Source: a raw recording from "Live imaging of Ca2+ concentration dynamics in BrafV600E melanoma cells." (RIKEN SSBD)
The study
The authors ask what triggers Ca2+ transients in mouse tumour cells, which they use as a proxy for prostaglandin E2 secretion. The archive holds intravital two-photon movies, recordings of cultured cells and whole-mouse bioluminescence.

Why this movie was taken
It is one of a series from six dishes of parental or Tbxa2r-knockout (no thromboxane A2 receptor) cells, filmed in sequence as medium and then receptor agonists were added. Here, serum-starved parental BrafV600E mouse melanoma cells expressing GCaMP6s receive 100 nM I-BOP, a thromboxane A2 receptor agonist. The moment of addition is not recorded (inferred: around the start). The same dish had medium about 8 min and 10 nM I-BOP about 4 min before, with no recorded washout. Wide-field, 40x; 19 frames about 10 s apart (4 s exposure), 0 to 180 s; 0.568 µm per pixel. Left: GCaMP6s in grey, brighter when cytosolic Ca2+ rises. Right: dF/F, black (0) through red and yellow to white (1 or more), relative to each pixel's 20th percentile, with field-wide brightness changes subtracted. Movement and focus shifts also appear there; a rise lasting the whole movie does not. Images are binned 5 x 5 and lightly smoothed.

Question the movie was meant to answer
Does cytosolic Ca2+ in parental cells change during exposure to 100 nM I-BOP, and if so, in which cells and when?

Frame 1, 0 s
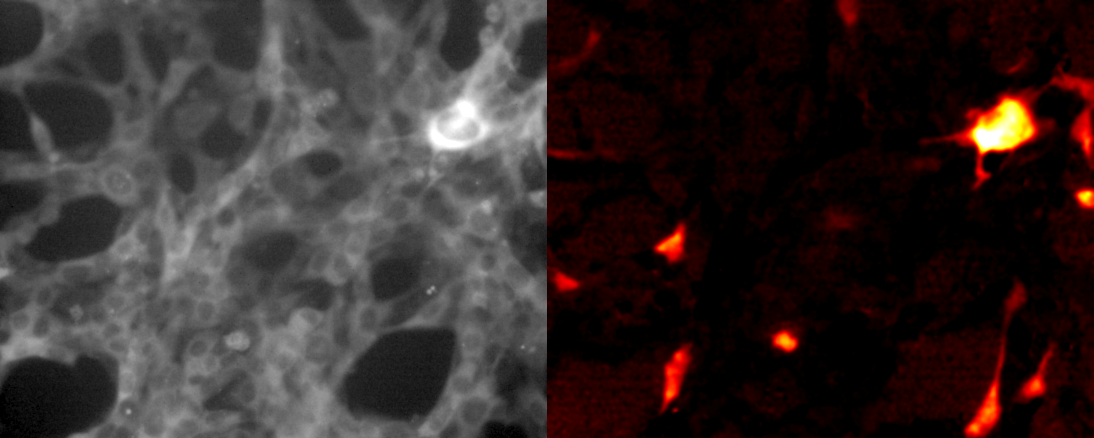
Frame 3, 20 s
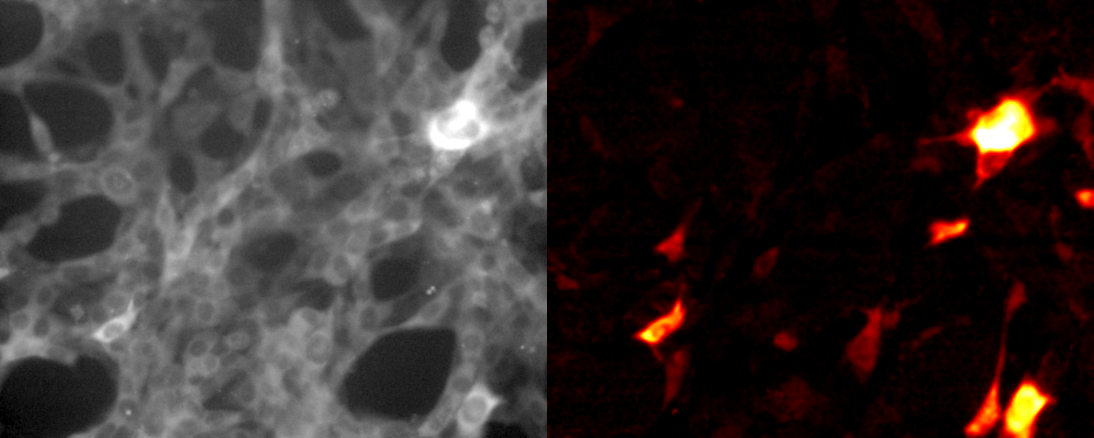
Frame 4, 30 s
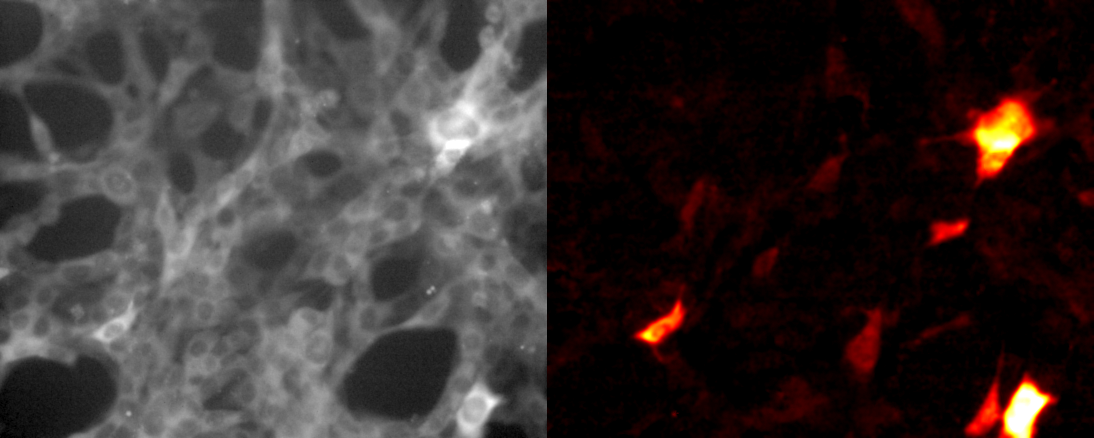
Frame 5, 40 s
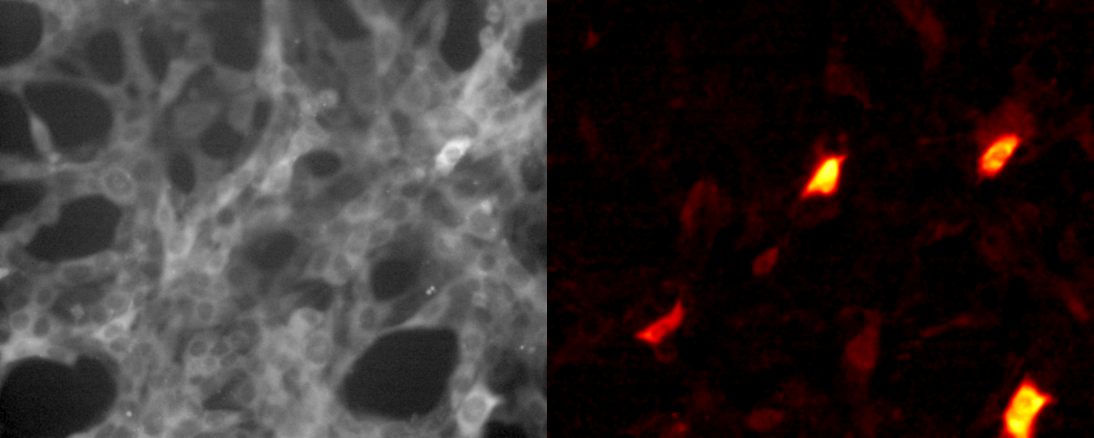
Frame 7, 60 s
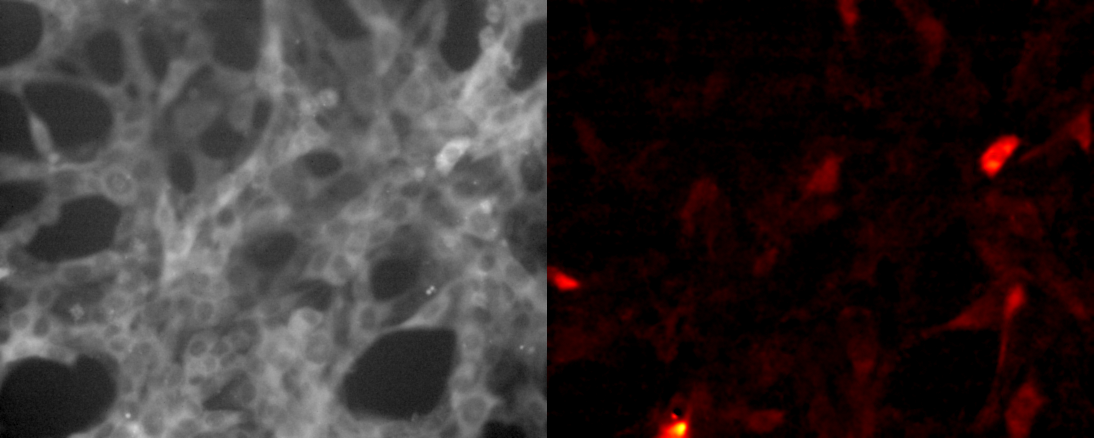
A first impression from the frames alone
Activity from the first 40 s appears to replay about 90 s later, with a similar order and similar decay. Seen: the compact cell switches on at 10 s, peaks around 20 s and is nearly clear at 40 s. It switches on again at 100 s, peaks at 110 s and is clear at 130 s. The broad cell is saturated at 10-20 s, dimmer at 30 s and a residue at 40 s; after 90 s more it is saturated at 100-110 s, halved at 120 s and a residue at 130 s. The broad cell is up at least 10 s before the compact cell both times. The notes record the shared re-firing, but not that rise, plateau and fall keep nearly the same timetable. Inference: this could be weak local coupling, a diffusible factor such as a prostanoid or ATP, or cells reset together by handling or addition and sharing a recovery time. Two cycles of a few cells could also match by chance.

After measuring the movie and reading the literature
Four melanoma cells re-fire together after about 90 s
In one dish of melanoma cells, four of the 17 cells that were lit by calcium at the start lit up again together roughly 85-97 s later, but 13 did not, the timing was not copied exactly, and two cycles of so few cells cannot show that they are linked.

Of 17 cells lit by Ca2+ in the first 20 s, 13 stayed dark around 100 s and four re-fired together. That is the whole finding, in one movie. The test that should decide whether timing is shared failed: it found nothing at 90 s but also missed a replay that I planted, so it says nothing either way.

The four are the broad cell, the compact cell below it, the cell with a process near the gap, and a thin structure at the right edge that may belong to the broad cell. They are real Ca2+ events: visible in the raw panel, sharply outlined, with no repeated frames and almost no movement. A weak fifth spot re-fires too if counted separately.

'Replay' is too strong. The broad and compact cells return after 85-87 s and the edge structure after 90 s, at any level used; the process cell gives 64-98 s because a brighter neighbour overlaps it. The compact cell rises last both times, but its second lag behind the broad cell is less than a frame. The other three were already on when filming began, so their first rise order is unknown. Other repeaters kept shorter intervals, one firing three times about 70 s apart. The second shut-off is tighter than the first, 4.7 against 15.5 s, though only 4.7 against 9.8 s without the process cell.

Is the shared second firing more than chance? Five of 14 later onsets fall in one frame, p = 0.023, rising to 0.12 or 0.53 if one or two are not independent and 0.34 with a two-frame window. The test was chosen after seeing the pattern. In five other movies at most 2 early cells re-fired together (of 11 and of 28), and two of those movies had too few early cells to tell.

The simplest reading is that cells spiking on their own clocks after a crowded start included a few with recovery times near 90 s. Simulated independent cells can cluster this way, with parameters I chose. Refractory, cell-specific Ca2+ spiking is established in HEK cells (PMC10754692). Against it, a small round pair joins the second event for the first time. A common trigger is possible: field brightness drops about 6% in that frame, but a similar drop elsewhere had no such effect. Spread from the broad cell fits poorly, since a cell 144 um away rises before one 66 um away. Cause, coupling and any role of I-BOP are untested.

The source paper, probably Konishi et al. 2021, could not be read. Longer filming at 1 Hz with the addition time recorded would decide.

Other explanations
1. A common trigger near 90-100 s (released factor, handling, temperature or flow), about 15%. For: five onsets in one frame; field brightness drops about 6% (dark gaps about 12%) between frames 10 and 11, the largest drop of this movie. Against: brightness partly recovers in the next frame; WT2 100 nM has a 5% drop at the same frame without an onset cluster; 13 of 17 early cells do not respond.

2. Local coupling or a diffusible signal from the broad cell, about 15%. For: the compact cell (66 um) rises 2-8 s after it at the second firing; the broad cell's fine processes approach the edge structure (47 um). Against: the process cell at 144 um rises within about 2 s of the broad cell by interpolation, before the compact cell, so there is no distance-ordered spread. First rises were not filmed. The edge structure may be part of the broad cell, although it falls about 10 s earlier at the first firing and 5 s earlier at the second.

3. Pure coincidence of unrelated spikes, about 10%. Uniform re-firing puts four of seven in two adjacent frames 14% of the time, and three of six (edge merged with broad) 46%.

4. Optical or display artefact, under 2%: sharp separate outlines, different time courses, events present in the raw panel, no duplicate frames, negligible drift. Spill from a neighbour does distort the process cell's timing.

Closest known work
Nearest: PMC10754692 (passages opened): IP3-driven Ca2+ spike sequences in stimulated HEK cells, with random timing, refractoriness, store refilling and strong cell-to-cell variability. Same: repeated spikes with cell-specific intervals. Left as new: only that 4 of 17 early melanoma cells re-fired within about one frame of each other, once, in one movie.

PMC5226819 (passages opened): a model in which gap junctions pull agonist-driven oscillators into a shared rhythm led by the most sensitive cells. Same: would fit a tightening second event and a leading cell. Differs: a simulation of neighbour synchrony, not cells up to 144 um apart with silent cells between.

PMC10945702 (passages opened): MDCK Ca2+ transients cause PGE2-mediated spread of PKA activity; Methods note that adjacent cells may show transients simultaneously, and the Discussion cites frequent Ca2+ transients in melanoma. Differs: MDCK cells; the passages read describe no group replay.

PMC6299091 (search abstract only, a check, not opened): synchronised Ca2+ oscillations through connexin-43 in feather mesenchyme. Differs: a tissue-wide network.

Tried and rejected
Field-wide frame correlation against time shift, with per-cell random shifts (the reader's own test): no excess at 90 s (p = 0.70; 0.68). It also failed when I injected the replay into up to all 13 non-repeating early cells (p = 0.98 at 90 s), so this negative does not count. The raw lag-90 value does respond (-0.11 observed, +0.28 with full injection), which supports 'not field-wide' only.

The first onset scan (8 of 21 onsets in one frame, p = 0.0008) counted fragments of single cells more than once and was replaced by a check.

No single lag fits all: best whole-frame lag is 90 s for broad and compact, 100 s for process and edge.

The process cell's 97 s interval, given firmly at first, depends on the level chosen (64-98 s) because of overlap with a neighbour.

Duplicate frames, drift, saturation and field subtraction were checked and rejected as causes of the events.

